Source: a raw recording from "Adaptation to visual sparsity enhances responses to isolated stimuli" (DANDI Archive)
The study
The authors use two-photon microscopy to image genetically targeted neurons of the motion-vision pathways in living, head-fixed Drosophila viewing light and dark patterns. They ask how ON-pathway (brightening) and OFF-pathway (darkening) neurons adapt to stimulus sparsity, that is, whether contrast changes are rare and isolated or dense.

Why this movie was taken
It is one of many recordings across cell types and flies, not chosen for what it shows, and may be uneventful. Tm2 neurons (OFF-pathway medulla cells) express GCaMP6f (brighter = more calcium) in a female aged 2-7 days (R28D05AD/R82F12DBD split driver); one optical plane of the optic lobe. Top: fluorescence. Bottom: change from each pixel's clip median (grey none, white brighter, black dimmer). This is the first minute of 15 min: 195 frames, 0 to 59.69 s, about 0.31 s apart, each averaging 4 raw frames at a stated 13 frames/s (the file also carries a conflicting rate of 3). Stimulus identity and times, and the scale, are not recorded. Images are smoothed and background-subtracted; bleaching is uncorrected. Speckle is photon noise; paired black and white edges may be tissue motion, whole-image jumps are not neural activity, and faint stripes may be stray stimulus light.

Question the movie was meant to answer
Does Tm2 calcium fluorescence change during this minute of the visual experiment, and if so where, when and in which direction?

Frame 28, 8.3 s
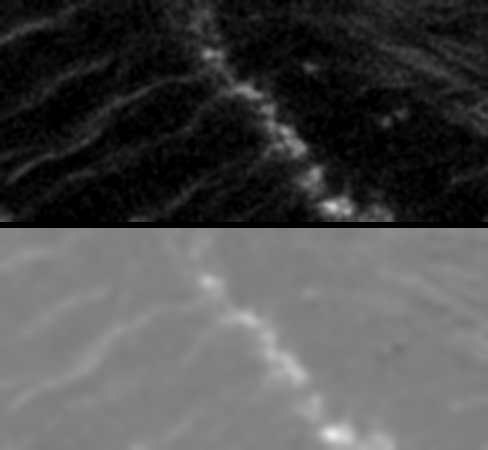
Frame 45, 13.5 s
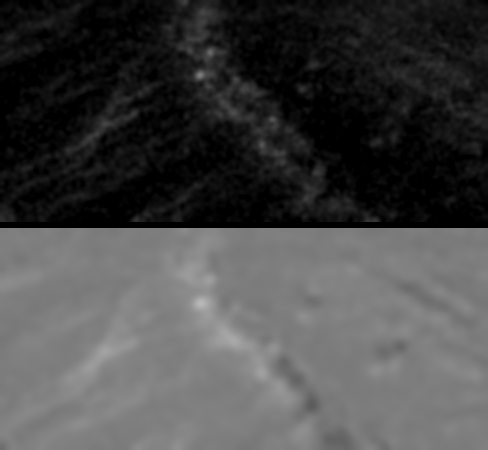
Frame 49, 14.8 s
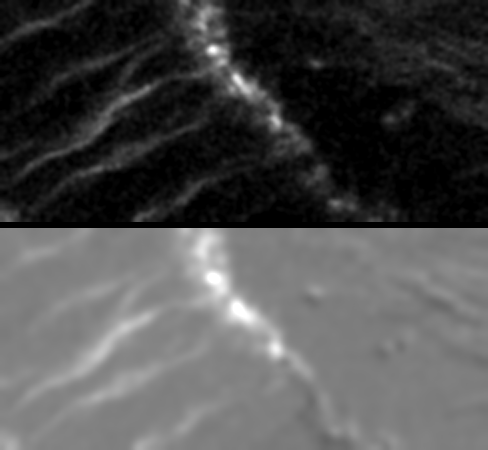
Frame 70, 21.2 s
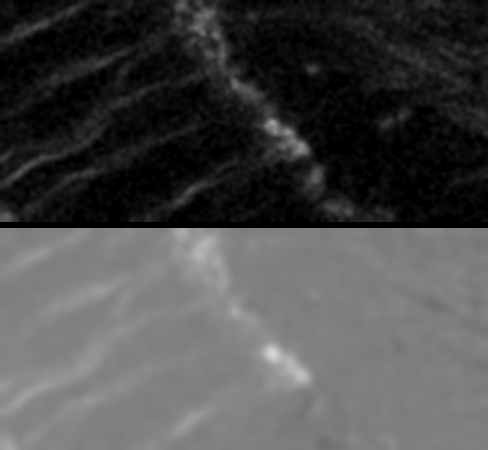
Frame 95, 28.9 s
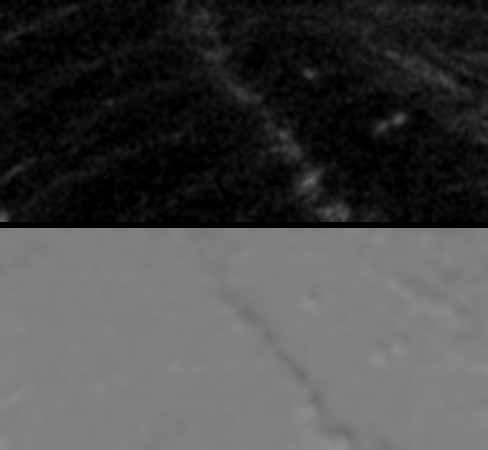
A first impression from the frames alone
A prolonged, spatially bounded Tm2 calcium rise unlike the sub-second waves. Seen: GCaMP6f in near and middle arbors and several fibres climbs from 12.6 s, plateaus at about 15-16 s and fades by about 25 s. It ends at a fairly sharp boundary past the middle. The same cells clear calcium within about a second after the waves. The other Tm2 fly has no counterpart. Inference: drive was sustained in part of the visual field. Candidates are local darkening by the fly's own leg during grooming, a change of gaze or retinal position, modulatory input, or altered focus. Rise and plateau at both image positions argue against the displacement creating it.

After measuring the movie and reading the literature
Ten-second calcium surge with lost visual responses
In one fly, part of a row of vision neurons stayed bright with calcium for about ten seconds while the row missed brief responses seen at the same clock times in another fly, and the part that had brightened was slower to respond again, but the recording cannot say why.

The tests that would settle the cause (a red marker, fly and eye video, the stimulus log) cannot be run. What follows is one episode in one fly.

Tm2 neurons here normally answer stimuli with calcium pulses of about a second. From about 12.5 to 25 s, six of twelve strip segments and several fibres rose to three to five times above baseline, held for some three seconds, and faded slowly. The rise survives without registration and with a displacement-tolerant measure. Three lower segments stayed flat. The first reader's observation is confirmed, except that the edge creeps: segments just above it peaked four seconds after the top.

Brief responses in this minute fall on a clock of about six seconds. The other same-minute Tm2 fly responded at all nine times. This fly responded in 12 of 12 segments at 7.7 s, 2 at 19.7 s, 0 at 25.5 s, 4 at 32 s, 7 at 37.8 s, then 12 at each of the last three. The Tm3 fly shares the timing but was weak at 25.5 s, so the loss at 19.7 s is firmer. Because stimulus content is unrecorded, weaker stimuli cannot be excluded.

Recovery was graded. At 32 s, strongly raised segments gave 5-15% of their response at 56.4 s, weakly raised ones 28-30%, flat ones 60-79%. Strip position and plateau height are confounded in one event, and the edge segment does not fit cleanly.

The image was displaced through the episode and relaxed with the fluorescence, so a depth shift may contribute. It is unlikely to be the main cause, because the lower strip is unchanged and the bright fibres match those lit visually at 7.7 s. The first reader's two-position argument is weak, since the displaced frames carry a filled border. Frame averaging and saturation cannot produce the plateau.

The statement that no other Tm2 fly has a counterpart is partly wrong. rec_16123793 has a much larger, unbounded rise after marked movement. It is a relative, not a replicate. rec_16123759 has none.

Two causes are nearly level: temporary abnormal depolarisation with local after-silence (about 35%) and covering or shading of the eye (about 33%). The first explains the smooth plateau and graded recovery; the second better explains why three segments that never rose missed responses. Movement or focus, state and retinal movement follow.

The abstract does not mention this; the full paper was not found. The nearest opened paper, PMC8371135, images Tm2 but shows no such episode in the passages read.

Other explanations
A. Eye partly covered or shaded (leg, debris, fluid), about 33%. For: explains the silent lower strip, movement and retinotopic border, and OFF cells should rise in local darkening; partial uncovering could also give lower-first recovery. Against: no leg seen; grooming sweeps run at 5-7 Hz in bouts of about 2 s (PMC8694699, abstract only), unlike one smooth plateau; Tm2 is generally thought transient (established knowledge).

B. Focus or tissue displacement as main cause, about 17%. For: dF/F tracks displacement closely; some fibres seen before 25 s are not seen later. Against: lower strip +0.02, right bundle -0.12; fibre pattern matches the 7.7 s visual event, correlation 0.87. The lower strip kept a high match to its reference (mostly 0.91-0.96), so its missing responses are not a lost plane. The first reader's two-position argument is weak: frames 46-47 have a filled top border, so the brief jump is at least partly alignment.

C. Modulatory or behavioural-state drive, about 10%. May last seconds; border and lost responses unexpected.

D. Retinal muscle movement, about 5%. Shifts receptive fields and activates visual neurons (PMC10103069); the passages read do not report a ten-second loss.

E. Different or weaker stimuli at the missed times. Cannot be excluded: stimulus content is unrecorded. In the other Tm2 fly the 19.7 and 25.5 s responses are 0.91 and 0.69 of their later partners; in this fly they are about 0. But the Tm3 fly also responds in only 2 of 10 bands at 25.5 s, so the 19.7 s loss is the firmer one.

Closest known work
Nearest opened: PMC8371135 (passages). Same: two-photon calcium imaging of OFF-pathway neurons including Tm2. Differs: receptive fields and ON decrements; the passages read have no prolonged bounded rise. Left as new: one bounded rise of about ten seconds with missed responses and graded recovery, cause unknown.
PMC10103069 (opened, passages): self-generated retinal movement shifts receptive fields and activates visual neurons; different cells, brief events.
PMC12214772 (opened, passages): larval brain motion and deformation change fluorescence unevenly even for calcium-insensitive proteins; supports taking rival B seriously.
PMC8694699 (not opened, abstract): grooming rhythm.
PMC8047013 (not opened, abstract): mammalian spreading depolarisation with prolonged electrical silencing; similar sequence, other animal. Spreading depolarisation in insects is a memory-based lead; one search returned no fly paper.

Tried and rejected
PROCESSING: averaging four raw frames (0.31 s) cannot create a plateau of seconds; the difference panel was not used for measurement. There are no near-duplicate frames, and the darkest tenth of pixels is the same before, during and after (-14.3, -14.9, -14.8, -14.4), although background was already subtracted upstream. A single plane and a one-minute excerpt could hide depth movement or similar episodes later; the authors' alignment affected frames 45-48. So processing did not make the rise, but a depth shift could add to it.
OTHER: saturation is negligible in the plateau. Whole-image gain: lower strip and right bundle do not rise. Brightness pulling alignment: r = 0.03 outside the episode. Slow indicator decay: the same cells clear in 1-2 s after other events.
FAILED OR DISCARDED: first registration call failed; brute-force registration hit its limit in frames 45-48, so un-registered and ridge measures were used; the 57.6 s null window overlapped a response; segment 11 was left out of the rank correlation as an edge segment, and it goes against the pattern of unaffected lower segments (plateau 1.05, 32 s ratio 0.14).
AGAINST THE READING: at 44 s the top two segments were still reduced (0.35-0.41 of 49.8 s) but the other strongly raised ones were not (0.90-1.03; rank correlation -0.56), so delayed recovery is supported at two to three stimulus times only.

